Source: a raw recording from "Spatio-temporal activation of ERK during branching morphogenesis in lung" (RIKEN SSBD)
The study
The authors film isolated embryonic mouse lung epithelium expressing a cytoplasmic ERK FRET biosensor (hyBRET-ERK-NES strain). Other movies in the collection follow ERK activity in buds grown with FGF1 and compressed along or across their long axis, and in planar cultures stretched or compressed on a silicone membrane.

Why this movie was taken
It is the collection's actin recording under FGF1 plus a MEK inhibitor; MEK is the kinase that activates ERK. A bud (in Matrigel, inferred) is treated with 500 ng/mL FGF1 and 1 µM PD0325901. When the drugs were added relative to the first frame is unknown. Left: F-actin labelled with SiR-actin (1 µM, added about 1 h before imaging), two-photon, grey; brightness also depends on dye uptake. Right: transmitted light, same field. ERK activity is not shown. The fluorescence is a single plane, so movement in depth can change what is seen. There are 68 frames, 1 min apart, 0 to 67 min by the file clocks (the archive lists 2 min). Pixel size is given as 0.499 µm; panels were downsized from 800 to 600 pixels and it is not stated which size this refers to. Contrast is fixed; frames are not registered. No untreated control is in this file.

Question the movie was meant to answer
How do F-actin signal and bud shape behave over about an hour with FGF1 and MEK inhibitor present?

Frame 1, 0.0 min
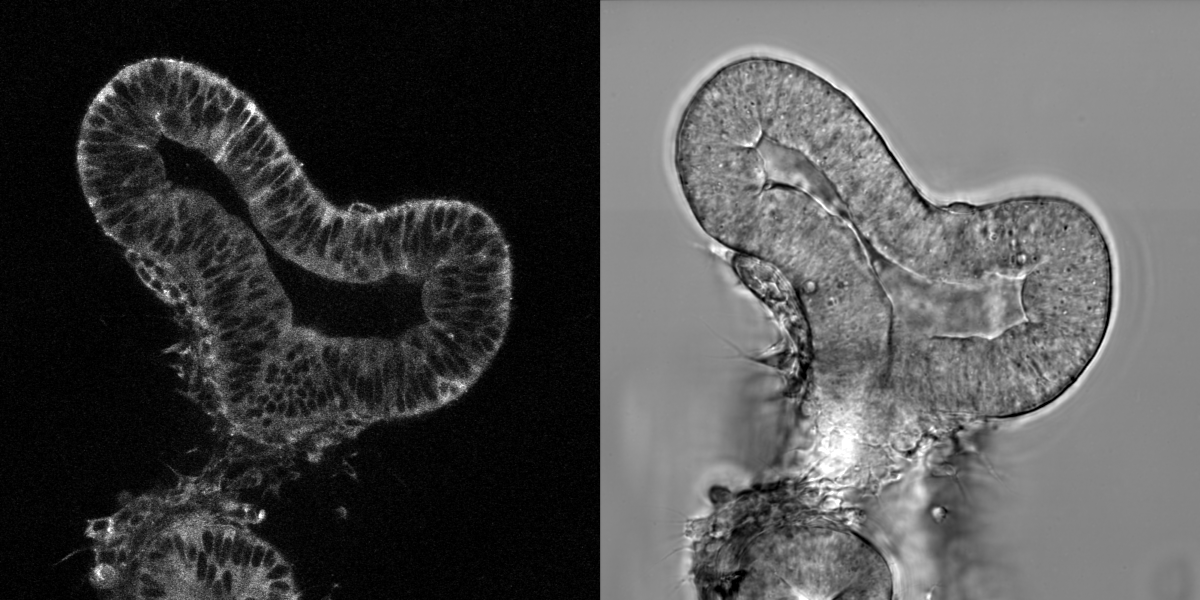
The bud is a closed epithelial tube one pseudostratified layer thick, with its apical faces around a lumen and its basal faces toward the matrix. Tall cells span the wall in both lobes, and their dark, elongated interiors, probably mostly nuclei that exclude the actin probe, lie at staggered depths. Near the stalk the profiles become small and rounded, as expected where the optical plane cuts cells crosswise. Spiky, protrusive cells around the stalk and flatter ones on the bud surface are probably leftover mesenchyme.

In lung development, mesenchymal FGF10 acts through epithelial FGFR2 to drive bud outgrowth; in mesenchyme-free culture, FGF1 substitutes. Receptor signalling runs through Ras, RAF and MEK to ERK, while cortical actomyosin sets cell shape and tissue curvature. PD0325901 should block the MEK step while leaving other FGF receptor outputs available, so the experiment asks what actin and shape do with ERK activation suppressed.

At this point the epithelium is intact and polarized, with an open lumen and two smoothly rounded tips. SiR-actin marks lateral borders and is strongest along parts of the basal edge, including near the cleft. Most of the lumenal edge is no brighter than the wall behind it, but two small, intense foci sit where the far tip's apical surface folds at the end of the lumen, probably apices drawn together there. Dye entering from the basal side could contribute to the basal bias. Because drug timing is unknown, this may not be an untreated baseline.

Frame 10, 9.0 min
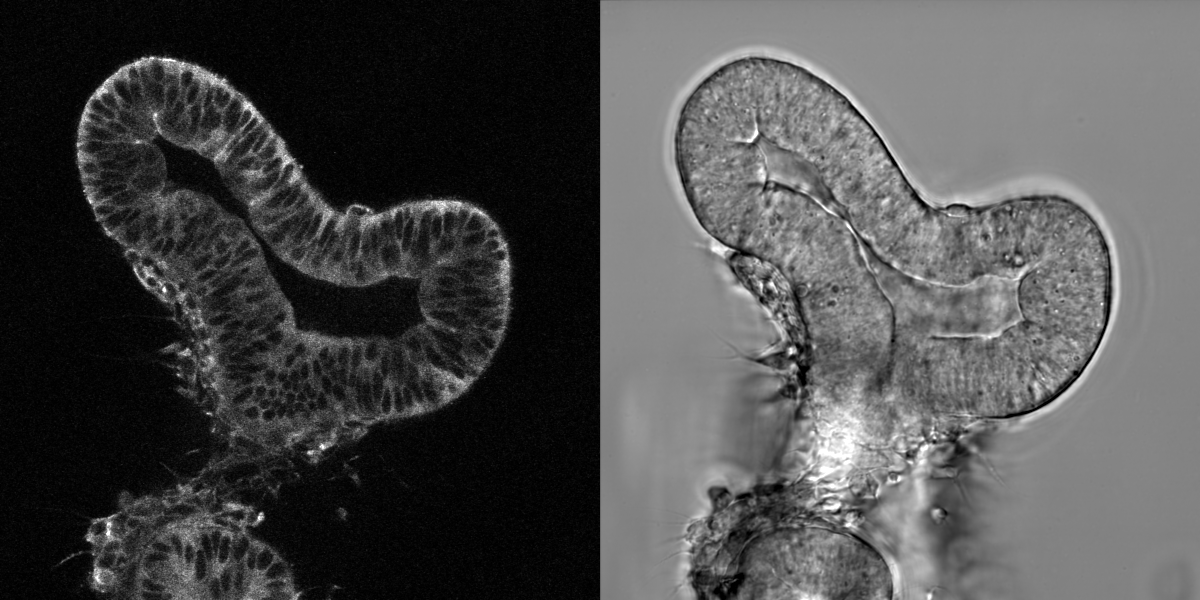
The tip epithelium is changing shape on its apical side while the lumen starts to empty. In the lobe away from the stalk, an apical face that was already gently bowed moves a little further into the lumen and the groove at its base deepens, so it reads as a rounded cushion; transmitted light shows the same curve. The nearer tip already carries a similar bulge, which rounds slightly more at about 3 to 6 min and then relaxes. The far lumen compartment loses about 15% of its sectioned area and the nearer one about 6%.

The basal surface moves too, though by only a few percent of the wall's thickness: the far tip edges outward and the wall between tip and cleft shifts inward. Tip cells have probably lengthened or shifted volume apically, or their apical surface has expanded and buckled inward. Falling lumen pressure or a small change in the optical plane could contribute. With no control or ERK readout, the reshaping cannot be assigned to MEK inhibition.

SiR-actin becomes somewhat more continuous along the basal edge of the bowing lobe, while a few strong lateral borders in the opposite limb fade. The lumenal edge gains only slightly, so nothing yet points to strong apical actin accumulation driving the bulge.

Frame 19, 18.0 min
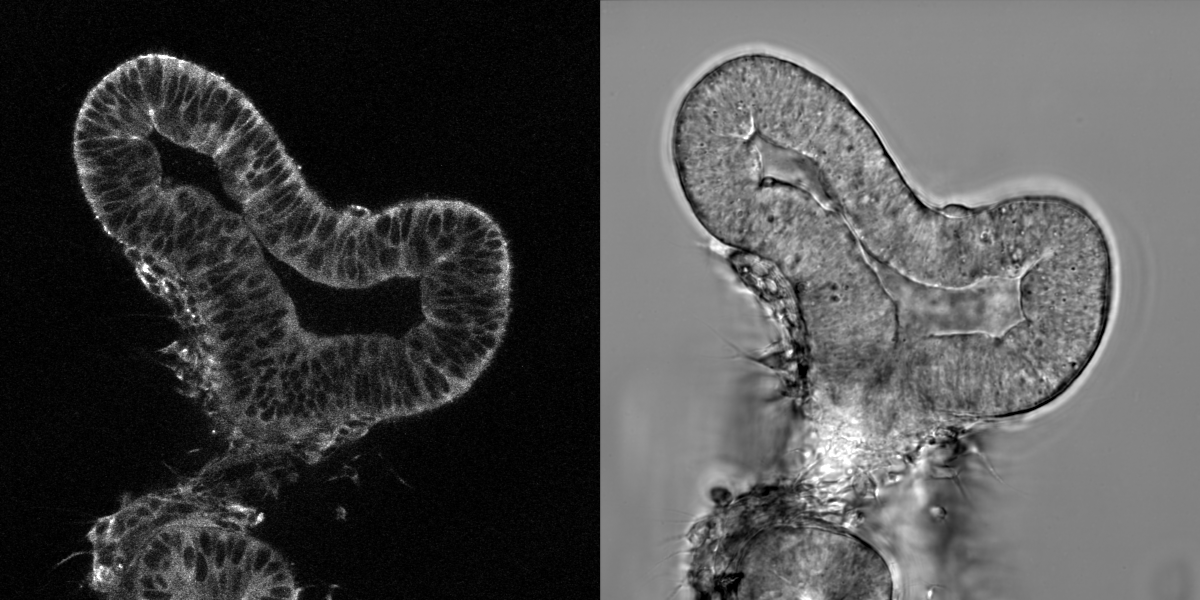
The bud keeps reshaping, and the change now reaches the neck of the far lobe. There the two walls draw together until their apical faces nearly touch, and the lumen beyond them becomes a compact, angular pocket. The cushion at the far tip persists but no longer advances clearly. Fluid may be shifting between compartments as the walls bend, though one plane cannot show whether the lumen has closed. The far tip's basal surface is also moving outward, by now several percent of a wall thickness beyond its starting place, while stalk and neighbouring bud show no matching shift. That could be slow extension of the lobe or tilting; it is too little to call outgrowth.

The apical edge beneath the cleft becomes brighter than the wall behind it, and the two apical foci at the far tip strengthen, the first sign of apical actin gaining on the rest. In the limb bordering the pocket, several lateral borders carry strong SiR-actin at about 10 to 14 min, then dim by 18 min. This suggests transient local cortical changes, or cells tilting through the plane, rather than steady actin loss.

A cell body beside the lumen looks rounded around 12 min, possibly entering mitosis, but no division is visible. A small round body in the groove beside the cushion becomes clearer; a bleb or rounding cell could explain it.

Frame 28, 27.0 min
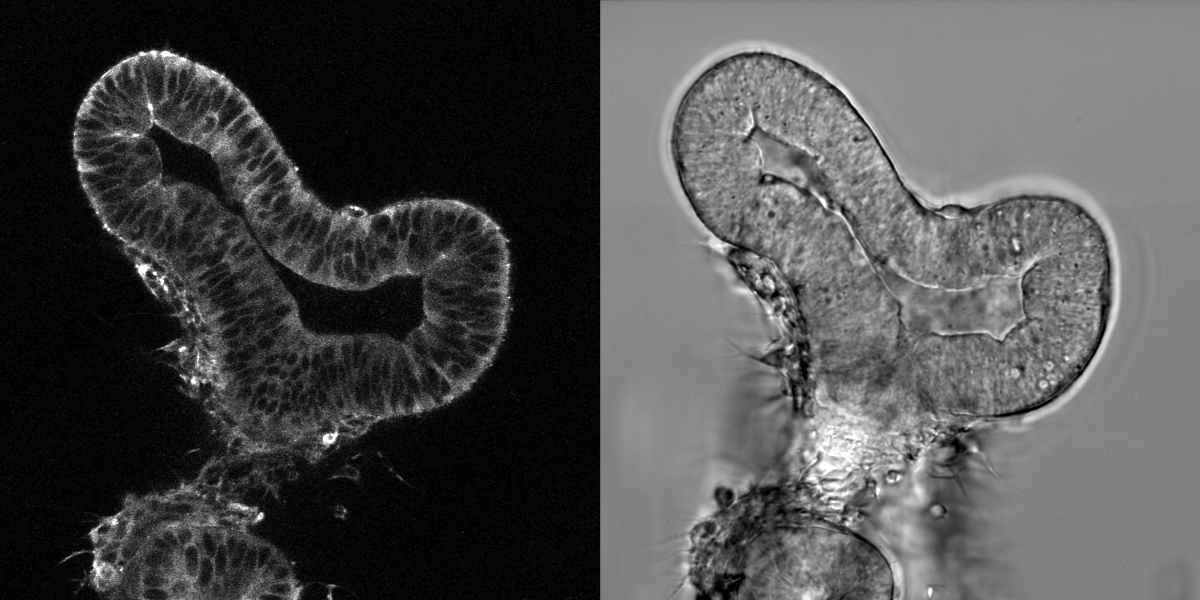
The epithelium is still closing in on its lumen, more gently than before. The narrow slit at the neck lengthens toward the nearer compartment as the opposed apical faces come together like a slow zipper, both lumen compartments lose roughly another 5%, and the far tip's basal surface continues to creep outward. The cushion and the angular pocket hold their form. The walls beneath the cleft and on the stalk side are now several percent thicker than at the start, so part of the lumen loss probably comes from cells lengthening apically, with fluid loss an alternative.

Apical F-actin is also rising. The lumenal edge beneath the cleft is now nearly twice as bright as the wall behind it, the inner edge of the far lobe's outer wall begins to stand out, and the two foci at the far tip approach the brightest basal label. Cortical reinforcement or a more perpendicular cut could produce this.

In the outer wall of the far lobe, a cell near the lumen becomes a distinct round profile outlined by SiR-actin from about 24 min, drawn out by 27 min. It may be rounding for mitosis, which in pseudostratified epithelia occurs apically, but no division is visible and a cell cut crosswise could look similar.

Beside the stalk, a probable mesenchymal cell becomes compact and intensely labelled between about 22 and 24 min, suggesting contraction, rounding or dying, or entry into the plane. Clear round vesicles or blebs also appear near the basal side of the lobe nearer the stalk, possibly local stress.

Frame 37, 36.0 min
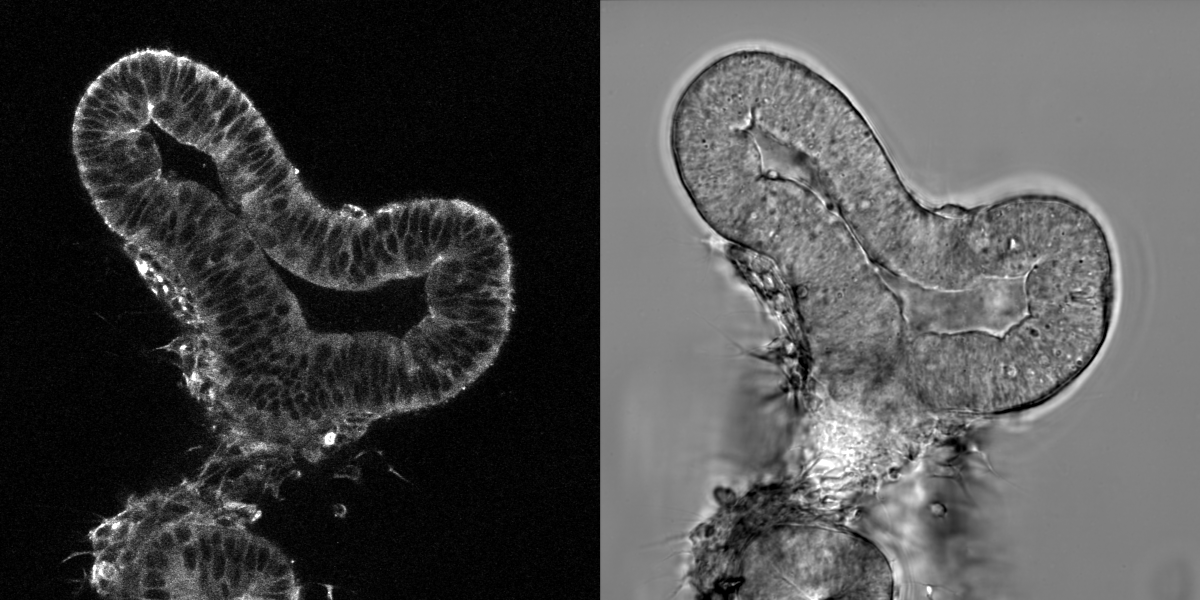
The epithelium continues to close the neck while it builds a visible apical cortex. The opposed apical faces come into closer contact and the slit between the two lumen compartments thins to near invisibility in the SiR-actin plane; the far pocket loses about a tenth of its area, and the nearer lumen is now about a fifth smaller than at the start. Wall thickening or local fluid loss could bring the faces together, but transmitted light still traces the apical boundary through the neck, so neither fusion nor a sealed lumen is established. The far tip's basal surface advances only slightly.

SiR-actin on the inner edge of the far lobe's outer wall rises to about 1.6 times the wall behind it, and the edge beneath the cleft stays near twice. The wall's own signal is unchanged, so apical actin is gaining specifically, or the dye now reaches it better. Near the cleft, several tall cells also show sharper lateral borders, perhaps from cortical actin changes or tilting through the plane.

The rounded cell in the far lobe's outer wall loses its distinct profile without a visible daughter pair, leaving mitosis unsupported.

The probable mesenchymal cell stays compact and intensely labelled, favouring lasting rounding or death over a brief contraction, and a second small compact body appears beside it from about 32 min. The clear basal vesicles become fewer, so any local stress is not visibly spreading in the epithelium.

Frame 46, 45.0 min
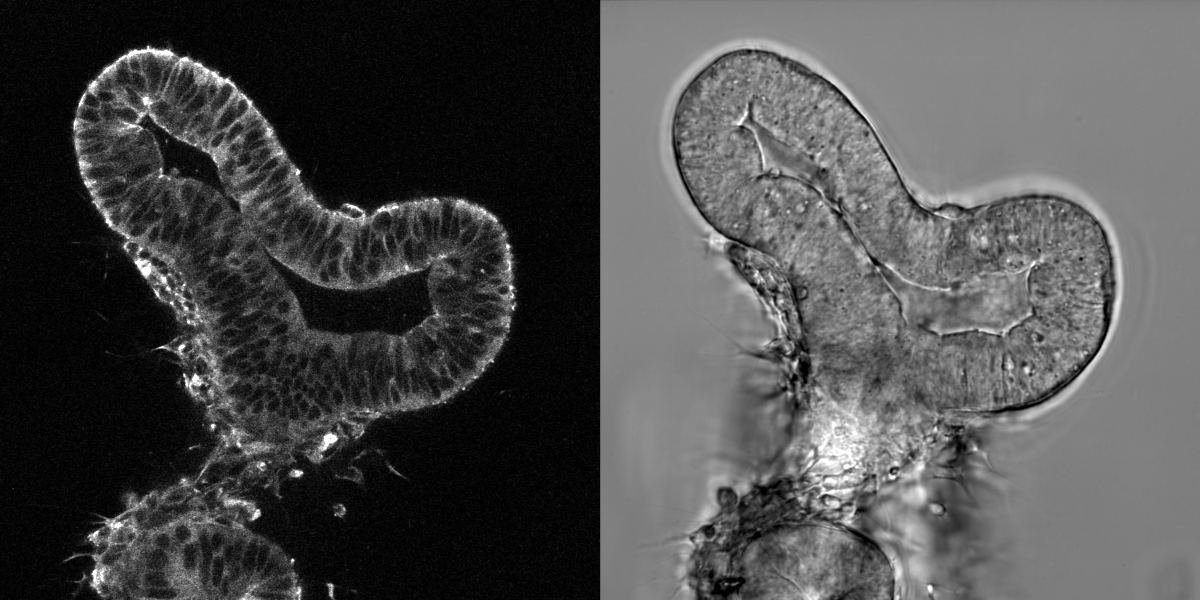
Apical actin keeps rising in the far lobe while the lumen there shrinks. On the inner edge of the far lobe's outer wall, SiR-actin is now about twice the wall behind it and comparable with the basal edge of the same wall, so the basal bias no longer holds in this region. The far pocket loses almost another fifth of its area, and the slit through the neck disappears from the SiR-actin plane over several cell widths by about 42 min. Transmitted light still traces the apical boundary there, so close apposition is better supported than fusion. Apical actomyosin may be tightening around the pocket, though fluid loss or a shift of plane could also shrink it.

The cushion at the far tip starts to flatten. In the lobe nearer the stalk the apical and basal edges of the tip both shift outward, with the apical edge moving slightly more, so the lumen end is being carried toward the tip; tilting or slow extension could do this.

In the stalk-side wall, a round, probe-excluding profile near the lumen stays distinct until about 44 min, then becomes less clear. Apical nuclear movement or mitotic rounding could explain it, but no division is visible. The small round body beside the cushion, visible earlier in transmitted light, now carries clearer SiR-actin from about 40 min, possibly a bleb.

The intensely labelled cell by the stalk stays compact until about 42 min, then becomes irregular and more elongated, so it may be respreading, fragmenting or moving through the plane.

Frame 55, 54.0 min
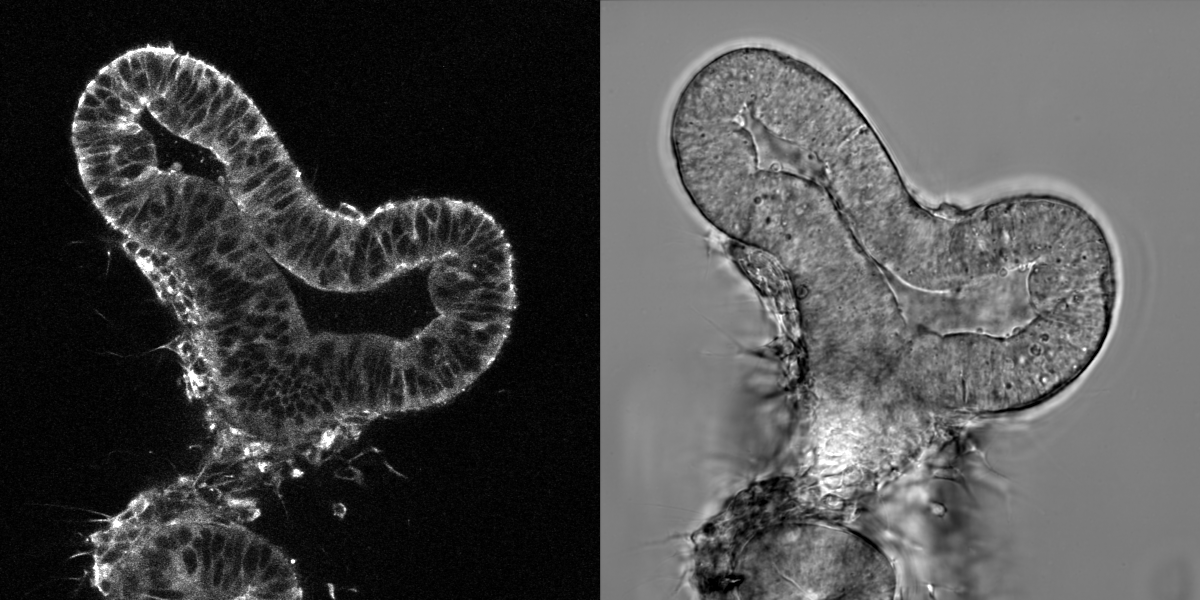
The far tip is now remodelling its apical surface as well as brightening. The folded end of the far lumen opens and reaches deeper toward the tip, the cells lining it become intensely labelled apically, about as bright as the brightest basal edge, and the cushion beside it straightens. Tip cells may be spreading previously drawn-together apices while reinforcing them with actin; an oblique cut through a folded apical surface could look similar. The far tip's basal surface creeps outward a little further, so the lumen end and tip surface are moving the same way.

The rise in SiR-actin is regional. The walls of the far tip brighten throughout and the inner edge of the nearer lobe's tip gains bright segments, whereas the stalk-side wall and the neighbouring epithelium do not. A simple tissue-wide increase in dye is therefore unlikely, though local access or tilting remains possible. The nearer tip's apical bulge changes little.

The small body beside the cushion becomes a distinct sphere, and a second appears near the neck from about 51 min, with faint specks in the lumen. Apical blebbing or shed fragments are likely, so limited cell stress is possible. The neck remains narrow without evidence of fusion.

The intensely labelled stalk cell is elongated and slightly less intense by 54 min, while several other compact, bright bodies appear among the stalk mesenchyme from about 48 min, suggesting rounding, fragmentation or dye uptake by dying cells.

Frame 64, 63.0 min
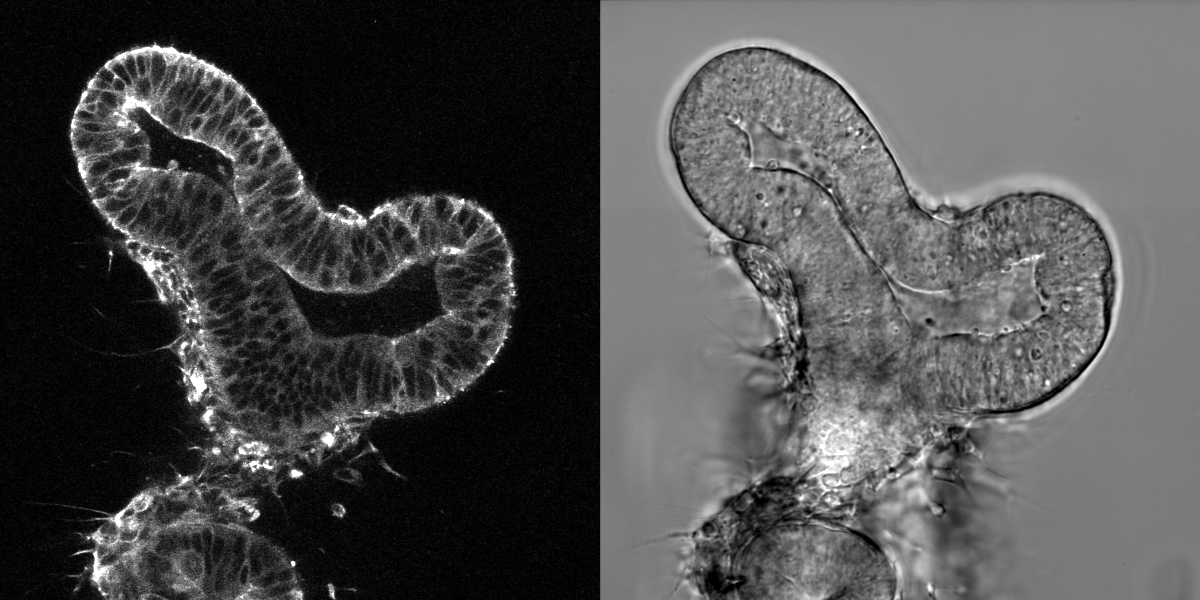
The far tip's apical surface becomes the brightest part of the bud. SiR-actin lining the opened end of the far lumen now exceeds the strongest basal label, while the basal edge around the same tip has nearly levelled off. A bright apical line also runs along the far pocket's inner edges and beneath the cleft, where it was already established and does not strengthen. Tip cells may be concentrating apical actomyosin where their apices fold, but a slanted cut through that fold or dye trapped in the lumen could add to it. The cell profiles near the stalk and in the neighbouring epithelium also change, so some movement through the plane is likely.

The nearer tip is stretching its lumen toward its end: the apical face flattens and moves toward the basal surface, so the tip wall is about a tenth thinner than at 54 min. Cells there have probably shortened, or the plane now cuts them differently. The far cushion is also nearly flat, so its earlier rounding was reversible, while the neck stays narrow.

In the stalk-side wall of the nearer lobe, one lateral border that had brightened first in its basal half is labelled from apex to base from about 58 min, probably a cortical actin change or a tilted contact. In the nearer lumen a labelled fragment is seen only at 62 min, consistent with loose shed material. More compact bright bodies accumulate around the stalk. No new branch or cleft appears.

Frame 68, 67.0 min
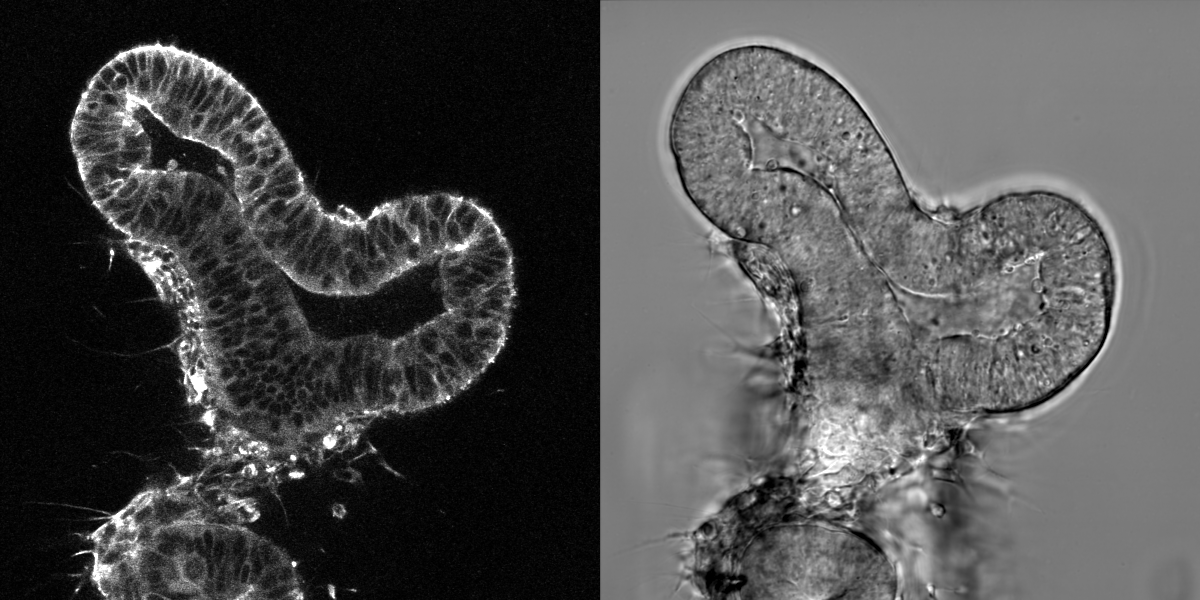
The epithelium ends the hour holding its form, with only small cell-scale changes. In the stalk-side wall of the nearer lobe, the border that SiR-actin marked from apex to base fades over about 64 to 67 min while its neighbours stay visible. That contact was therefore not lastingly reinforced: its cortical actin may have relaxed, or it may have tilted out of the plane. Tilting is plausible because the small, crosswise-cut cells near the stalk become clearer and the lumen edge of that lobe changes focus in transmitted light.

The intense apical lining of the far lumen's end, the apical line beneath the cleft, the narrow neck and the small bodies beside the lumen all persist, and the far cushion stays nearly flat. SiR-actin now draws a thin line along the closed neck, which supports two apposed apical surfaces rather than fusion. The intensely labelled stalk cell is compact again, so its earlier elongation was temporary.

Over the whole recording, the lumen shrank and narrowed early, the far tip moved slowly outward by roughly 6 to 10 µm, the cleft deepened, and no new branch formed. F-actin began basally biased and ended with apical labelling at the far tip as bright as the basal edge or brighter. Attributing this to MEK inhibition would require an FGF1-only control and an ERK readout.

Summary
The bud is a closed, pseudostratified epithelial tube. FGF1 activates its FGF receptors, PD0325901 should block MEK and hence ERK, and cortical actomyosin shapes its cells. SiR-actin at first marks lateral borders and most strongly the basal edge, with two small apical foci at the far tip.

From 0 to 18 min, the far tip's apical face rounded into the lumen as a cushion and the walls behind it closed in to leave a narrow neck and an angular pocket. Closure continued more slowly: the slit left the SiR-actin plane by about 42 min, the nearer lumen lost about a fifth of its area by 36 min, and the far pocket over two fifths by 45 min. An apical actin line was clear beneath the cleft by 27 to 36 min and along the far pocket by 36 to 45 min. From about 50 min the end of the far lumen opened toward the tip with an intensely labelled lining, and the cushion flattened. Small bodies, probably blebs or shed fragments, sat by the lumen.

The far tip moved outward steadily, by roughly 6 to 10 µm, while a floating cell and the neighbouring epithelium showed no matching drift; the nearer tip shifted less and its wall thinned late. The existing cleft deepened modestly. Slow extension, bending and tilting all remain possible.

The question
This movie answers partly. It describes behaviour over the hour, but cannot show what MEK inhibition caused. With both drugs present, the bud stayed intact, narrowed its lumen (0 versus 36 min), crept outward at the far tip, deepened its cleft and formed no new branch (0 versus 67 min). F-actin shifted from basal bias toward an apical cortex: on the far lobe's outer wall the apical edge rose from about equal to the wall behind it to about twice (0 versus 45 min), while the basal edge gained about a quarter. Uniform dye uptake does not explain this, because the neighbouring epithelium dimmed and the stalk-side wall did not brighten; local dye access, tilting and the probe itself remain possible. Overdosing SiR-actin malformed chick embryos, where 50 nM was safe (PMC8303455); 1 µM was used here. In human lung tip organoids, the same inhibitor made cells shorter and squamous, obvious only after days (PMC10281517), so an hour may be too short to see that. Unknown drug timing, a single plane, no ERK readout and no FGF1-only control prevent attribution.

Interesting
1. Apical actin rose at the far tip, and the cushion that formed by about 18 min flattened by 54 min as the lumen's end opened. Apical constriction, unfolding of a drawn-together apex, or a slanted cut could explain it. I am confident of the brightening and the shape change in this plane, not of the cause. Volume imaging with a genetic actin reporter, myosin and membrane labels, plus lumen pressure manipulation, would separate these.

2. The cleft deepened where a flattened cell or cells sit on the basal surface, while the apical face beneath shifted toward the lumen and the wall thickened. The wall may be bending as a unit, perhaps with local restraint. I am moderately sure of the deepening, but a role for those cells is a guess. Ablating them, or comparing buds without them, would test it.

3. Probable mesenchymal cells around the stalk show longer fine processes and brighter actin by 54 to 67 min, but compact, intensely labelled bodies also multiply there, from one at about 27 min to around ten. Protrusion may continue while other cells round up or die. Confidence is low to moderate, because focus and dye uptake matter. A death marker, a mesenchymal marker and ERK imaging, with and without inhibitor, would test this.

